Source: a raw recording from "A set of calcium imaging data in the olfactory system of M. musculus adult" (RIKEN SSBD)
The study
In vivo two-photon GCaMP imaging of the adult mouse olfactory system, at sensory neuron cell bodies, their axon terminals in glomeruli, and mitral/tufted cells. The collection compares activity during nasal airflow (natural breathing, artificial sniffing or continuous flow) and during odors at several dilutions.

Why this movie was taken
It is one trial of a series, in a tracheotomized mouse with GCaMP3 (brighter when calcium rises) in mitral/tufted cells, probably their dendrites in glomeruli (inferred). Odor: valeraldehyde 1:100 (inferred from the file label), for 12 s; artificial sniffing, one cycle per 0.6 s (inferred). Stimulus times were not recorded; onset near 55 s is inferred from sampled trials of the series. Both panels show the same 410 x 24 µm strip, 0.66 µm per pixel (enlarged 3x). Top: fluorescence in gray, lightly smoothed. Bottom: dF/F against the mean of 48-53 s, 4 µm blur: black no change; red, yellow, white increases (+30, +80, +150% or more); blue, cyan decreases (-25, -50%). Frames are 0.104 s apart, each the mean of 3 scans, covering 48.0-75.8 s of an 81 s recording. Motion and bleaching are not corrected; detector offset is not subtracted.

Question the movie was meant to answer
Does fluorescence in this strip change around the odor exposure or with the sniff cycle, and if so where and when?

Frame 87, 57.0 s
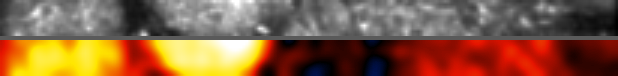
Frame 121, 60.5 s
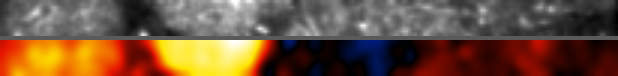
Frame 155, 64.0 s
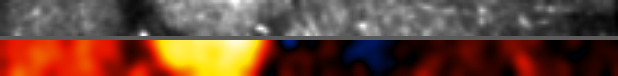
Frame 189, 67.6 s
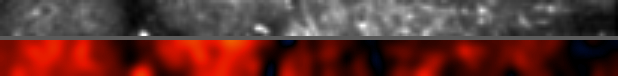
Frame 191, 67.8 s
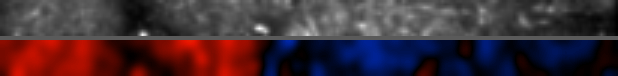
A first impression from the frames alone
Late glomerulus loses its sniff rhythm and settles below baseline after the odor, while its neighbors keep cycling. Seen: after responding strongly to the odor, this territory falls through baseline near 68.8 s and stays about 6-7% low until 75.8 s. From 69 s its sniff swing is below 0.5%, against about 2% before the odor. The first glomerulus just across the gap meanwhile shows a larger sniff swing than before the odor, and the bright neuropil keeps its rhythm. The territory therefore loses both level and pacing under the same airflow. Inference: receptor-specific adaptation of the sensory neurons that removes their airflow response, GABA acting on their terminals, or lasting hyperpolarization of the tufts. The opposite after-effects next door argue against a global change in airflow. The pre-odor rhythm was small, so its loss needs statistics.

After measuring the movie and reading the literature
After odor, one glomerulus barely follows the sniffs
In 4 of 4 trials in one mouse, one patch of the olfactory bulb that responded to an odor fell below its starting brightness afterwards and lost most of its small sniff rhythm for about 6 s, while the patch beside it followed the rhythm more strongly than before.

The decisive control is missing: no no-odor or weaker-dilution trial could be opened, so that the odor causes the change is inferred. The evidence is one glomerulus in four trials of one mouse.

Before the odor, the left-hand glomerulus carries a small rhythm at the 0.60 s sniff period, 2.6-4.0% in half-amplitude and above every off-frequency test in 4 of 4 trials. It is offset from the bright neuropil by about 0.16 cycle, so it is not simply scattered neuropil light. Valeraldehyde then more than doubles the glomerulus's fluorescence for 12 s.

After the odor, it crosses baseline at 69.0-70.1 s and settles 4.7-12.6% below its earlier level in 4 of 4 trials. The rhythm falls by 67-93%, and every tile of the territory agrees (6 of 6 in each trial). A half-size rhythm added back was detected.

Several measurements limit the claim. In 3 of 4 trials a weak rhythm remains above all off-frequencies, so the rhythm is mostly lost, not abolished. Before the odor it is unsteady, with 2 of 16 short windows as low as those afterwards. The far-right edge also loses 3-4% of its level in 3 of 4 trials, so part of the drop in level may not be local.

The swing change is local: in the first glomerulus and the bright neuropil, swing rises in every tile of all trials. A general fall in airflow cannot do this. Bleaching and the 0.3 µm motion are unlikely. Frame averaging and the excerpt treat both epochs alike, though the excerpt is too short to show recovery.

The leading inference is that airflow-paced excitation of this glomerulus is largely withdrawn for about 6 s after a strong response. Sensory neuron adaptation, presynaptic inhibition and dendritic after-hyperpolarization are all untested. In the first seconds the phase is still odor-like in 4 of 4 trials (69.6 s), so brief cancellation by lingering odor is plausible, but it does not explain the lowered level. The neighbor's after-signal decays and may also be lingering odor.

Post-odor suppression of excited glomeruli is known in mouse mitral/tufted dendrites (PMC13066794), and prolonged odor weakens later responses through the periphery (PMC4585128). What may be new is loss of most of the odor-free sniff rhythm in one glomerulus beside one whose rhythm grows. The likely source, Iwata and colleagues 2017, could not be read.

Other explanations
1. Global fall in airflow: excluded as the sole cause. Neuropil swing rises in 4 of 4 trials and the period stays 0.60 s.
2. Bleaching: under 5% for the swing. Baselines are 42.1, 45.7, 41.7, 43.8 in trials 12-15 with no steady fall, and the more strongly responding first glomerulus ends above baseline. It may add to the level drop, since the far-right edge also falls 3-4% in 3 of 4 trials.
3. Motion or focus: about 5%. All areas shift 1.1-1.6 display px (about 0.3 µm); shifts of 2-4 px change the mean by under 1%. Small axial shift is not excluded.
4. Scattered neuropil light making the pre-odor rhythm: argued against by the phase difference in 4 of 4 trials and because it should have risen. It may supply the residue.
5. Cancellation by lingering odor: about 10%. The odor phase (+0.30) is nearly opposite the airflow phase (-0.16), and at 69.6 s the phase is still odor-like (+0.19 to +0.32) in 4 of 4 trials, so early cancellation is plausible. It would not explain the lowered level.
6. Spontaneous waning of an unsteady rhythm: about 5-10%. Such dips occur in 2 of 16 pre-odor windows, but their persistence after odor in 4 of 4 trials makes chance unlikely. A no-odor trial would settle it.
7. Indicator nonlinearity: probably exaggerates the swing loss, but still needs a calcium fall (inference).

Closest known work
Nearest: PMC13066794 (opened). Mesoscale imaging of mitral/tufted glomerular dendrites in awake mice; responses after odor are anticorrelated with those during odor, partly through suppression of glomeruli the odor excited; odor information lasts 10-50 s. Same: post-odor suppression of an excited glomerulus. Left as possibly new: loss of most of the odor-free sniff rhythm in one glomerulus beside one whose rhythm grows, under artificial sniffing. No sniff-locked analysis was found in the passages read.
PMC4585128 (opened): a 30 s odor weakens later odor responses for minutes, attributed to sensory neuron adaptation. Differs: tests odor responses, not the odor-free rhythm.
PMC8059884 (opened): suppressed mitral/tufted calcium often accompanies lower glutamate input. Differs: during odor.
PMC13116878 (opened): basal glomerular activity partly driven by spontaneous and airflow-evoked sensory spiking. Differs: long odor, no significant net change (p = 0.13).
PMC6596515 (airflow patterns): could not be opened. Patterson 2013: only cited in a check, not read. PMC5719977, PMC12506969, PMC7335155: keyword passages only, nothing closer.

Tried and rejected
Duplicate frames: none; saturation 0.03% of pixels. Motion too small. Pre-odor drift within about 1.5 SE of zero. Insensitive measurement: a half-size rhythm was recovered. Window length: matched windows give the same result.
Averaging and excerpting: each frame averages 3 scans and the image is lightly smoothed, which lowers swing equally before and after, and about 5.8 frames per cycle avoids aliasing, so neither makes the difference (inference). The dF/F reference (48-53 s) scales both epochs alike. Uncorrected offset changes percentages but not the post/pre swing ratio. The excerpt ends at 75.8 s, so recovery within a trial is not seen.
Dropped claims: that the rhythm is abolished (a residue beats all off-frequencies in 3 of 4 trials); that neighbors prove an opposite mechanism (the first glomerulus's extra signal decays in all trials and is near baseline by 75 s in three). Peak-to-peak per cycle was not the main measure because noise inflates it (6.4-9.5% before, 3.4-4.5% after). A movie outside the list could not be opened.

